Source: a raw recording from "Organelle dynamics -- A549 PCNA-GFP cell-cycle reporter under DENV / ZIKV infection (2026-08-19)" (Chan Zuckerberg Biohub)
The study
Live A549 human lung adenocarcinoma cells, endogenously tagged with PCNA-GFP, were left uninfected or infected with Dengue or Zika virus at MOI 5 (70,000 cells seeded per well) and imaged in 3D on the mantis label-free and light-sheet microscope. The collection has 25 fields per condition, one well each.

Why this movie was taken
It is one field of the uninfected control, well B2, for comparison with the infected wells. Nobody chose it for what it shows, so it may be uneventful. Left: PCNA-GFP (white), a reporter of DNA replication foci in S phase. Right: label-free phase of the same field, one plane. There are 67 frames, 30 min apart, from 5 h to 38 h after the other wells were infected; 0.227 µm per pixel. The fluorescence is a projection that may not span the cells' whole depth, reduced in size and shown at gamma 0.55 with fixed contrast; the brightest parts can saturate. Bleaching, drift and focus are uncorrected. Fields of one well can overlap, so they are not independent replicates. Virtual-stain channels are not shown.

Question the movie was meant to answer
Without virus, how do the PCNA signal, the nuclei and the cells behave over these 33 hours?

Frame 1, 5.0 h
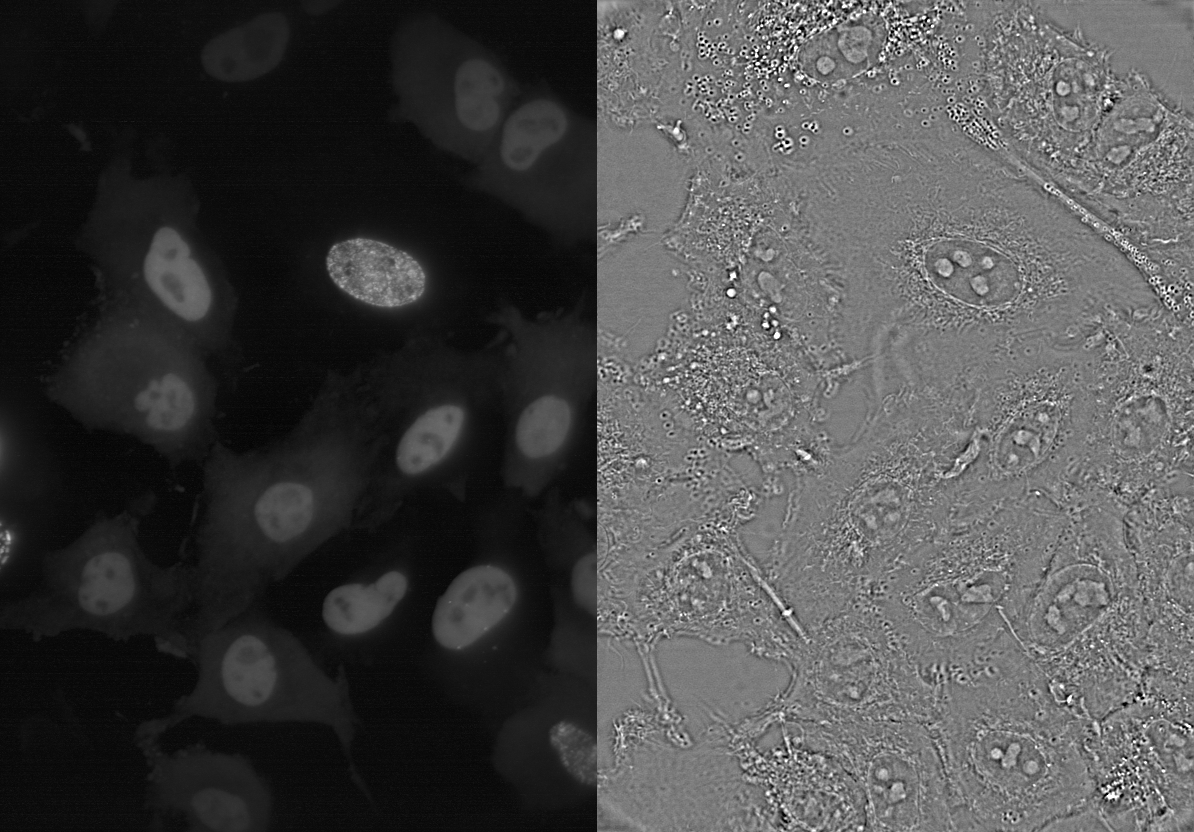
These A549 cells are spread and adherent, and each is moving through its own cell cycle, which the tagged PCNA makes readable. PCNA is the sliding clamp that encircles DNA and holds polymerases at the fork. It is known to be diffuse in the nucleoplasm outside S phase, to gather into many fine foci in early S, and then into fewer, coarser foci as late-replicating heterochromatin is copied. Without virus, the movie can show how often cells enter replication, finish it and divide, the baseline for judging the infected wells.

The population is asynchronous now. One large oval nucleus is packed with fine PCNA puncta throughout, so it is replicating, probably in early to mid S. A nucleus cut by the left border carries coarse, bright foci, suggesting later S. One at the lower right border mixes fine foci with a few brighter clumps; it is replicating, but one frame cannot tell a clumpy start of S from a later stage. A big nucleus right of centre in the lower field has only a few small spots on a diffuse background, so it may be just starting or just finishing replication. Most others hold smooth PCNA excluded from nucleoli, which phase shows as dense bodies; they are in G1 or G2, and one frame cannot separate these. Several also have faint cytoplasmic PCNA. Some cells are rich in granules, probably lipid droplets or vesicles, and no cell is clearly in mitosis.

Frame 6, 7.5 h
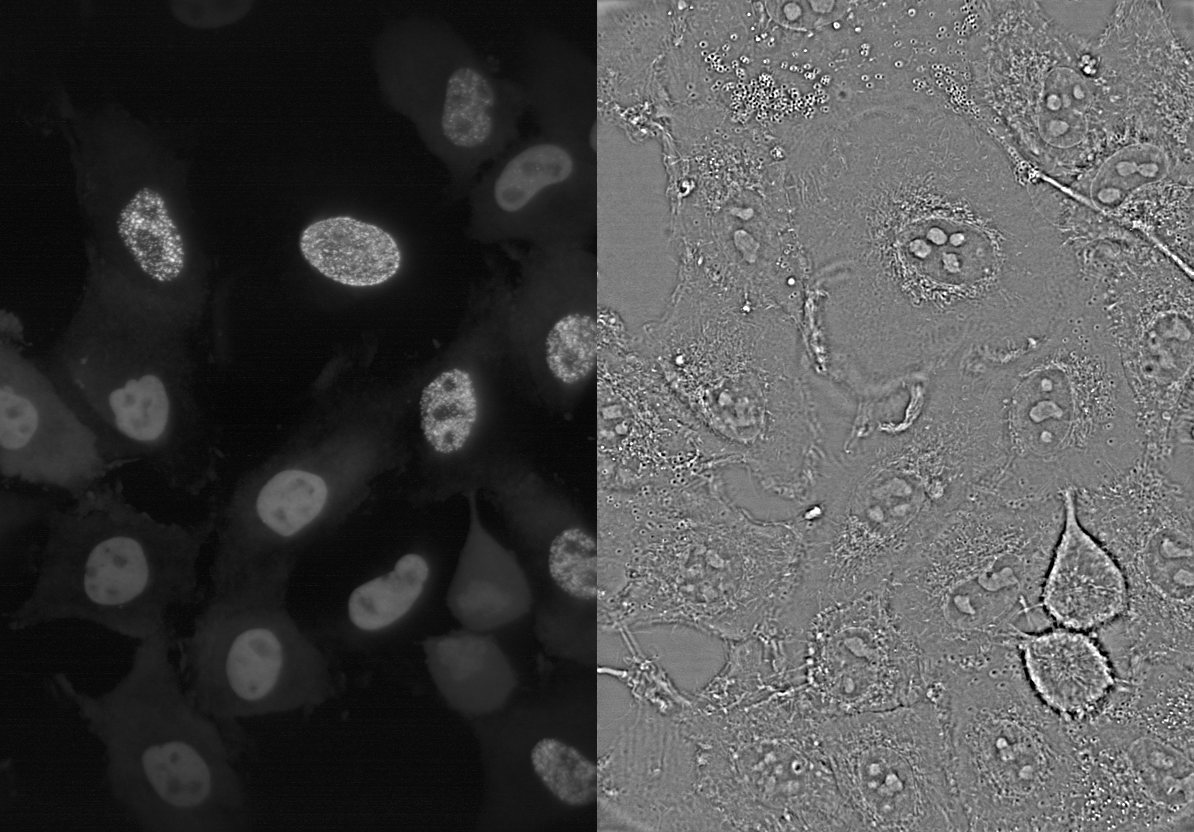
Several cells cross from G1 into S, and one divides. In the central-right cell, smooth PCNA breaks up into foci within half an hour (by 5.5 h), and four more nuclei follow: two at the right side by about 6 to 6.5 h, the upper right one by 7.0 to 7.5 h, and the upper left one at 7.5 h. Clamps are probably being loaded as origins fire, so these smooth nuclei were in G1. The large oval nucleus stays packed with fine foci, so its replication outlasts the interval.

The big nucleus with sparse spots was finishing S: its spots vanish by 5.5 h, it stays smooth, then the cell rounds up at 7.0 h with PCNA throughout, as expected after nuclear envelope breakdown. Two daughters are visible at 7.5 h, implying a G2 of only about 1.5 to 2 h. Each already holds a dim patch enriched in PCNA, so nuclear import is probably restarting within half an hour of the round stage. A rounded cell at the left edge flattens and regains nuclear PCNA, probably after its own division, which is not seen.

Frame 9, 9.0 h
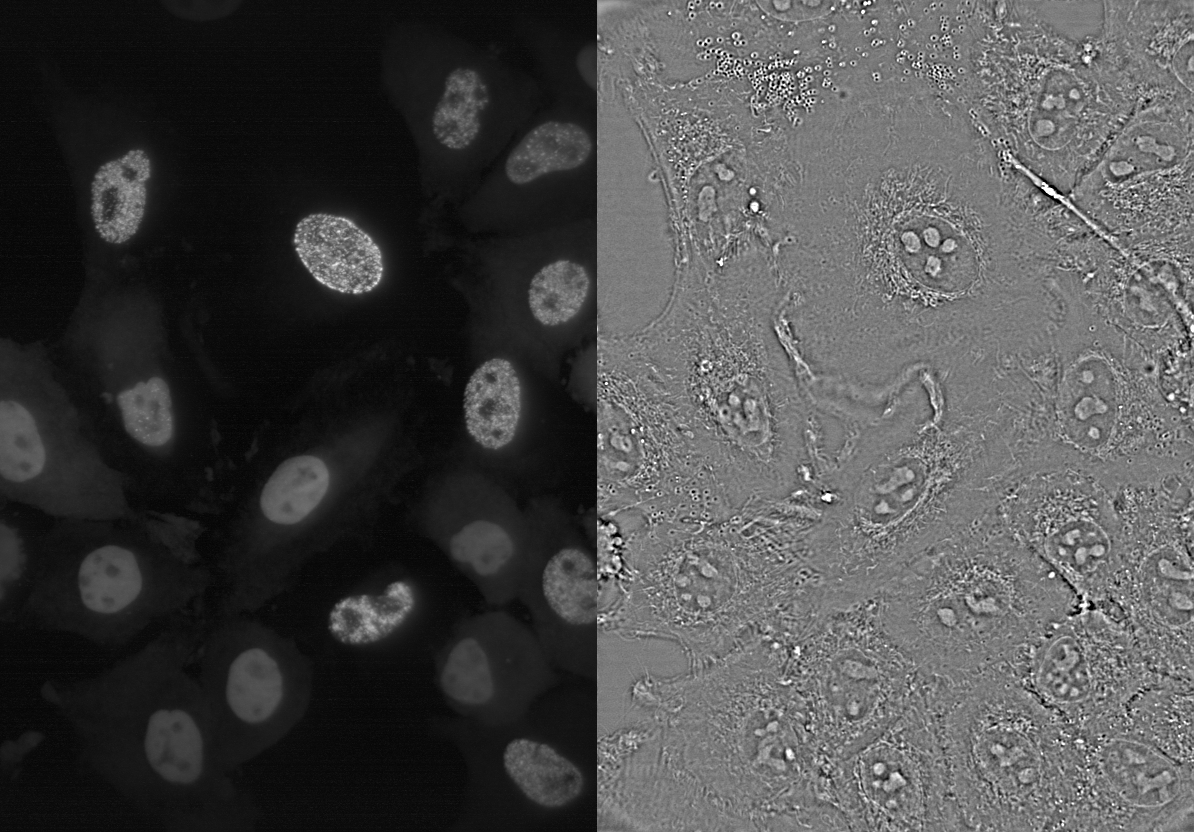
The two daughters have left mitosis and are rebuilding interphase cells. PCNA, only a dim patch in each at 7.5 h, is clearly concentrated in a nucleus by 8.0 h, so envelopes and nuclear import were probably restored within about an hour of the round stage. The upper daughter flattens first, while the lower is still rounded at 8.5 h. By 9.0 h both are spread and show nucleoli, as expected once ribosomal gene transcription resumes. Their PCNA is dim and smooth, consistent with early G1.

More cells enter S. The lobed nucleus turns patchy at 8.0 h and carries strong foci by 8.5 h. The kidney-shaped nucleus at upper right becomes punctate by 9.0 h, and the left nucleus below the replicating one looks slightly granular, perhaps just starting.

In the large oval nucleus, foci become coarser and line the nuclear edge. Replication is probably moving from early-firing chromatin into heterochromatin at the periphery, typical of mid S. Nuclei that entered S earlier keep their foci.

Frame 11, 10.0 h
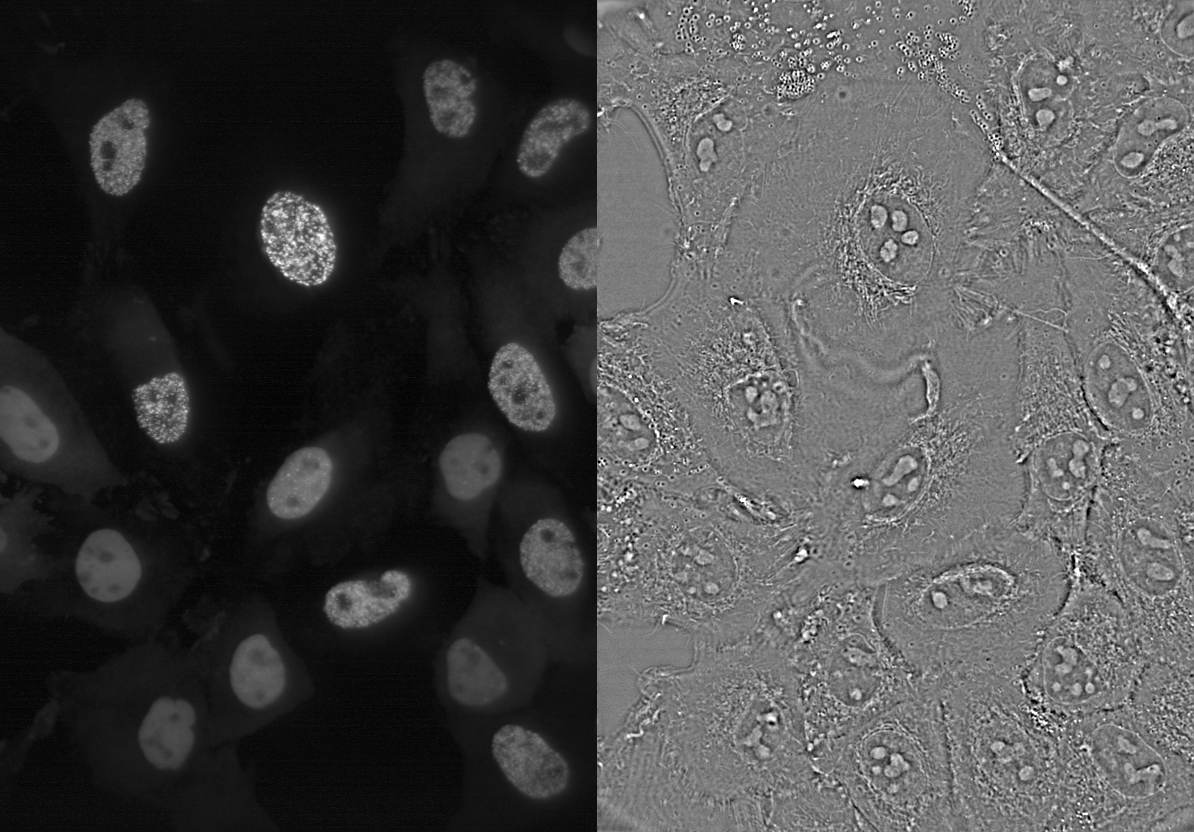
The left-hand cell suspected of starting S has now done so: its granular PCNA resolves into distinct foci by 9.5 h and dense, bright ones by 10.0 h, as clamps probably load at many active forks. The spindle-shaped central cell may be next. Its nucleus, smooth at 9.0 h, carries a few small puncta by 10.0 h while most PCNA stays diffuse. First origins firing is the likely reading, since it has been smooth so far, but repair sites could look similar; a spread of foci would settle it.

Cells already in S move further through it. The large oval nucleus has fewer-looking, brighter and coarser clusters with gaps between them, supporting a shift toward later-replicating chromatin, and the kidney-shaped nucleus at upper right has become strongly patchy.

The upper of the two new daughters crawls away from its sister, about 19 µm or one and a half nuclear diameters between 9.0 and 10.0 h, and its indented nucleus rounds out. It is thus motile within about 2.5 h of its birth, and its smooth PCNA still fits G1. No cell enters mitosis.

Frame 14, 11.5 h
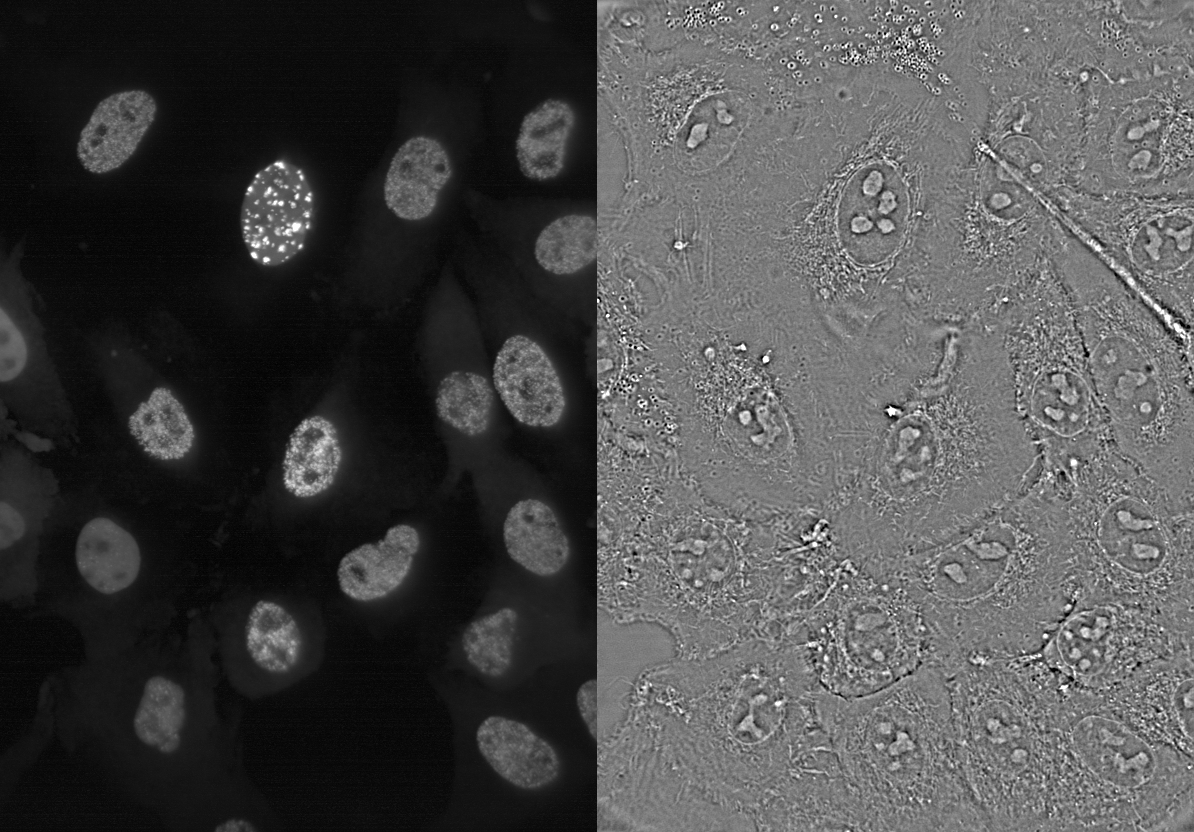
The large oval nucleus moves into late S. Its crowded clusters thin to separate, large, bright foci by 11.5 h, with smooth PCNA between them. Most early replicons are probably finished and their clamps unloaded, while the remaining forks concentrate in late-replicating heterochromatin, many at the nuclear edge. It has now been in S for at least 6.5 h.

S entry is confirmed in the spindle-shaped cell, whose sparse puncta spread by 10.5 h and become dense, bright foci by 11.0 h, so origin firing fits better than a few repair sites. Both daughters of the 7.5 h division enter S together: the crawling upper one and its lower right sister each go from a few puncta at 10.5 h to many foci by 11.0 h. Their G1 was therefore only about 3 h, short and matched between sisters, as expected if both inherited a similar commitment to replicate. A lower central nucleus also enters S. The left-hand nucleus that started earlier loses its bright spots to a finer, more even texture, perhaps because more forks become active.

Cells also spread into the empty gap at upper left, closing most of it. None enters mitosis.

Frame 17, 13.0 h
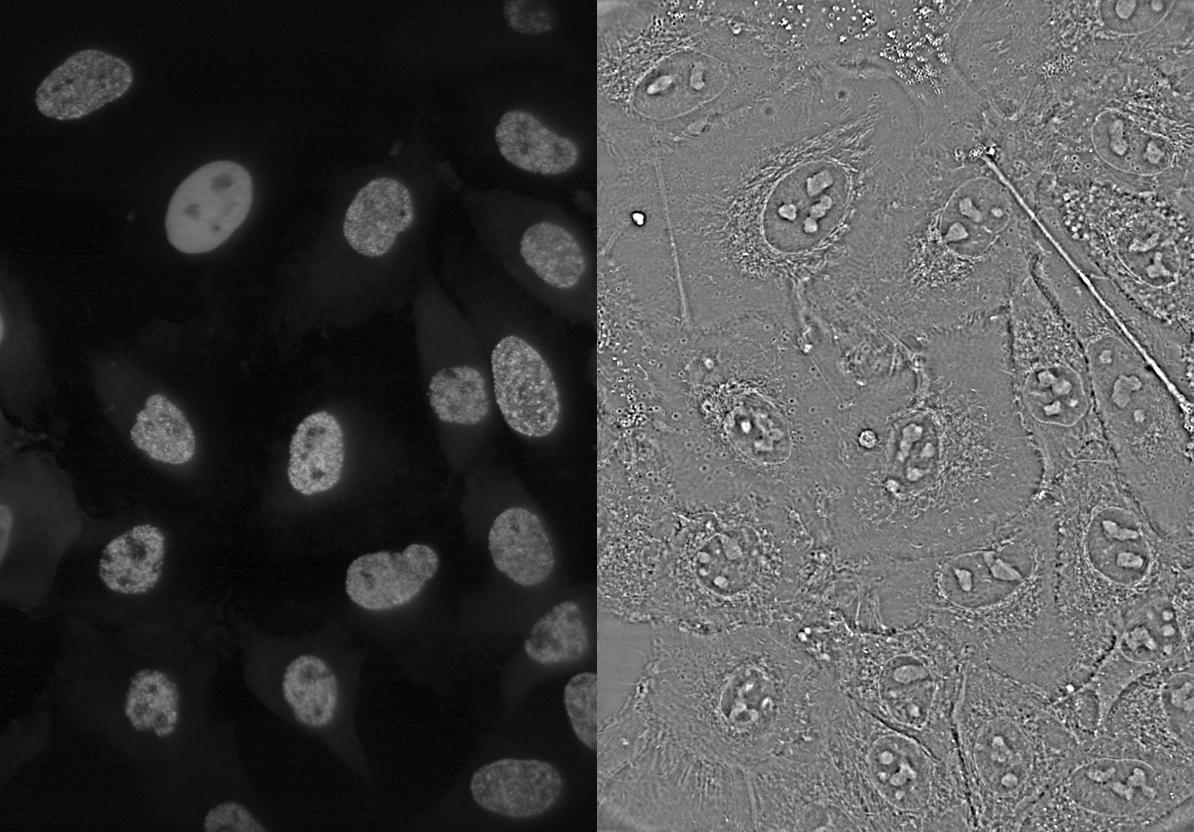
The large oval nucleus completes S phase and enters G2. Its bright late-replicating foci are nearly all gone by 12.0 h, leaving a few tiny specks, then one or so at 12.5 h and a smooth nucleus outside the nucleoli at 13.0 h. Clamps are probably unloaded as the last forks converge, returning PCNA to the soluble pool, which would explain the even, fairly bright nucleoplasm. Its S phase lasted at least 6.5 h. If its G2 matches the earlier divider's, mitosis should follow within about an hour.

Two lower-left cells enter S: one goes from smooth to coarse, bright patches between 11.5 and 12.0 h, while its faintly mottled neighbour gains distinct foci. The first then becomes finer-textured, as does the spindle-shaped cell, so a patchy burst settling into many small foci recurs at S entry here. Most visible nuclei now replicate, with none in mitosis, hinting at partial synchrony, although one field is a small sample.

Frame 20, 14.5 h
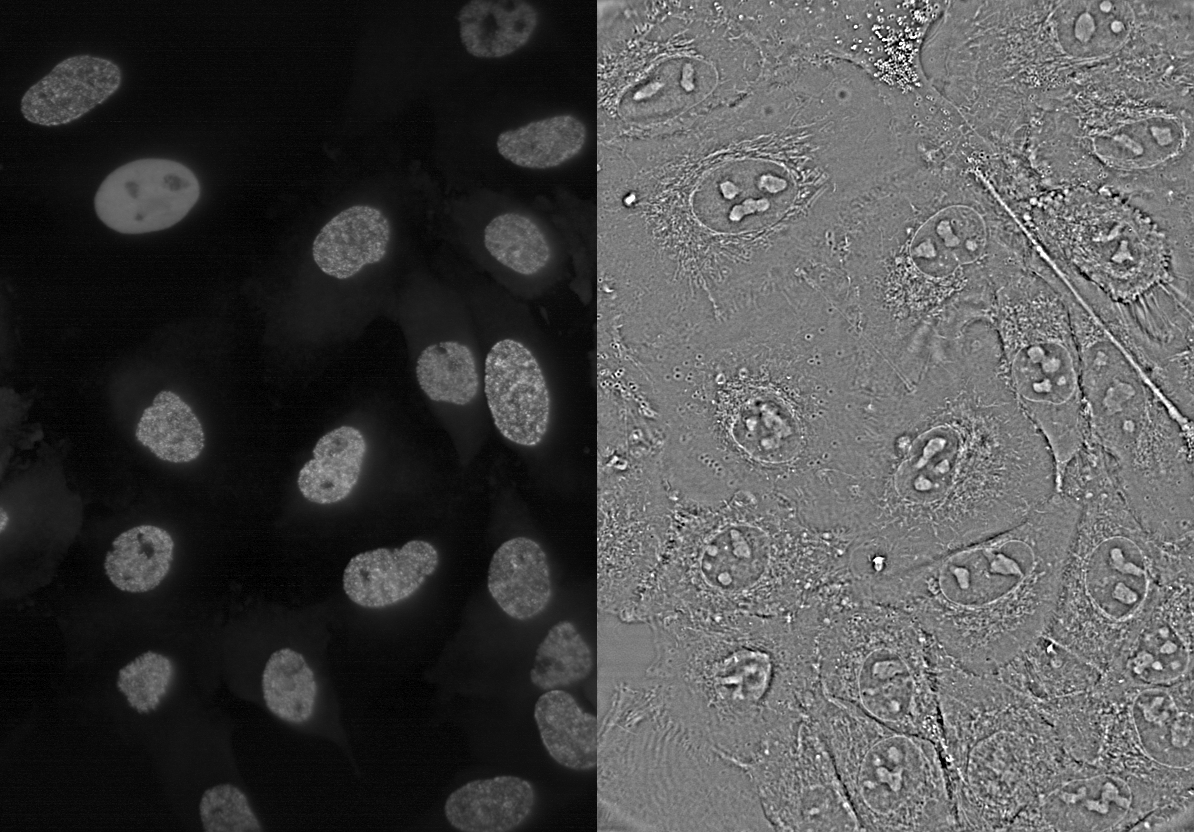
The large oval cell stays in G2: its PCNA remains smooth and bright through 14.5 h while the nucleus turns from upright to nearly horizontal and the cell crawls toward the left. My forecast of mitosis within an hour was wrong. With its last specks gone after 12.5 h, its G2 already lasts at least 1.5 h, so one sibling's timing is a poor guide.

The rest of the population keeps replicating. In the three left-hand and lower-left cells that entered S most recently, patchy PCNA settles into a finer, more even texture by about 14.0 h, supporting a coarse burst followed by dispersal over more forks. The large right-hand oval nucleus keeps dense foci, brighter and coarser at 14.5 h, perhaps moving into mid S.

Cell shape also changes. The granule-rich cell at upper right pulls in, leaving retraction fibres, and the lower-left nucleus becomes smaller and wrinkled. Both still show textured nuclear PCNA, so contraction or weaker spreading fits better than mitotic rounding. No cell divides.

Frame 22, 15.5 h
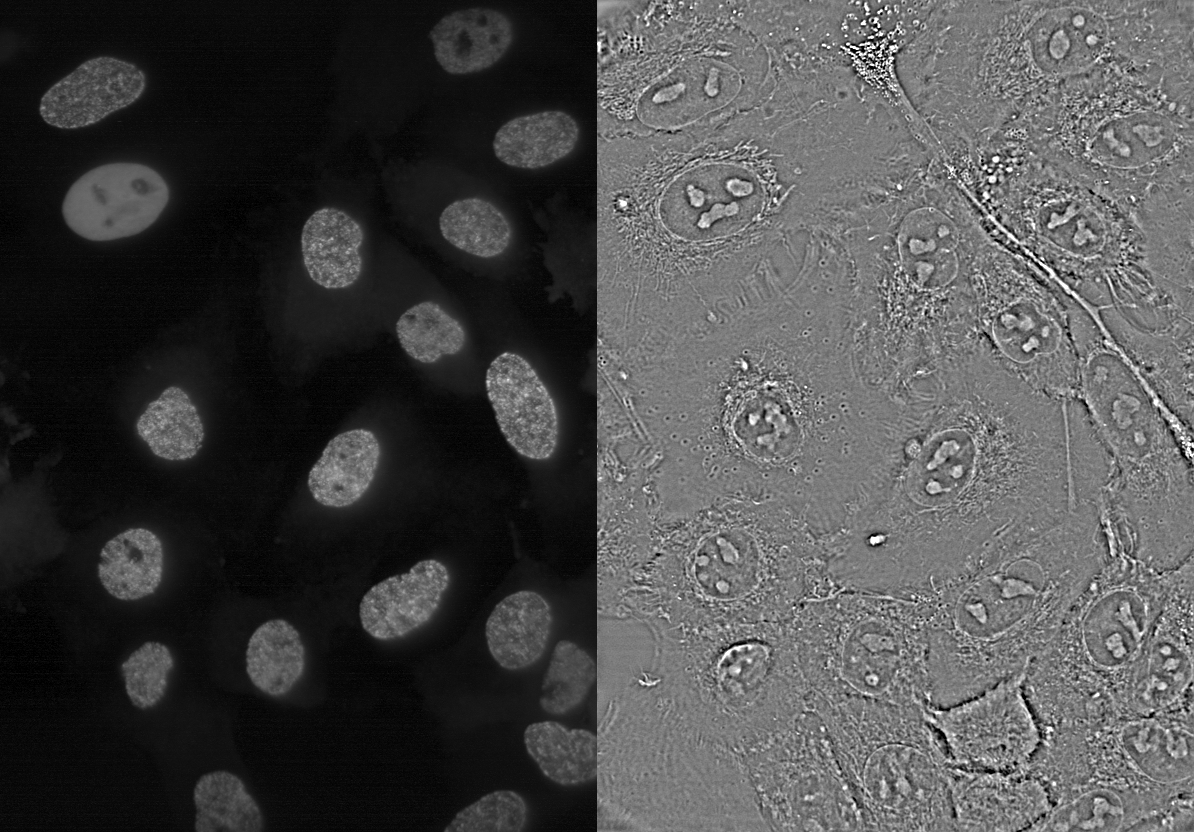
A cell that carries no visible PCNA-GFP divides near the lower right. At 14.5 h phase shows its nucleus as grainy, with less distinct nucleoli than its neighbours, perhaps condensing chromatin. By 15.0 h the cell has drawn in its margins around a central bar of dense material, probably aligned chromosomes, and by 15.5 h a cleft separates two angular halves. Nothing appears there in fluorescence, before or during division, so this cell probably lacks the tag or expresses it weakly; PCNA counts alone will miss some of the population.

The large oval cell remains in G2, its PCNA smooth for at least 2.5 h. The right-hand oval nucleus gains foci along its rim, and the upper central and lobed lower central nuclei coarsen, supporting progress toward mid S.

The contracted granule-rich cell was evidently migrating: its nucleus advances toward the field centre while retraction fibres stay behind. The cell below it also crawls upward, withdrawing its tail. The lower-left wrinkled nucleus smooths without dividing.

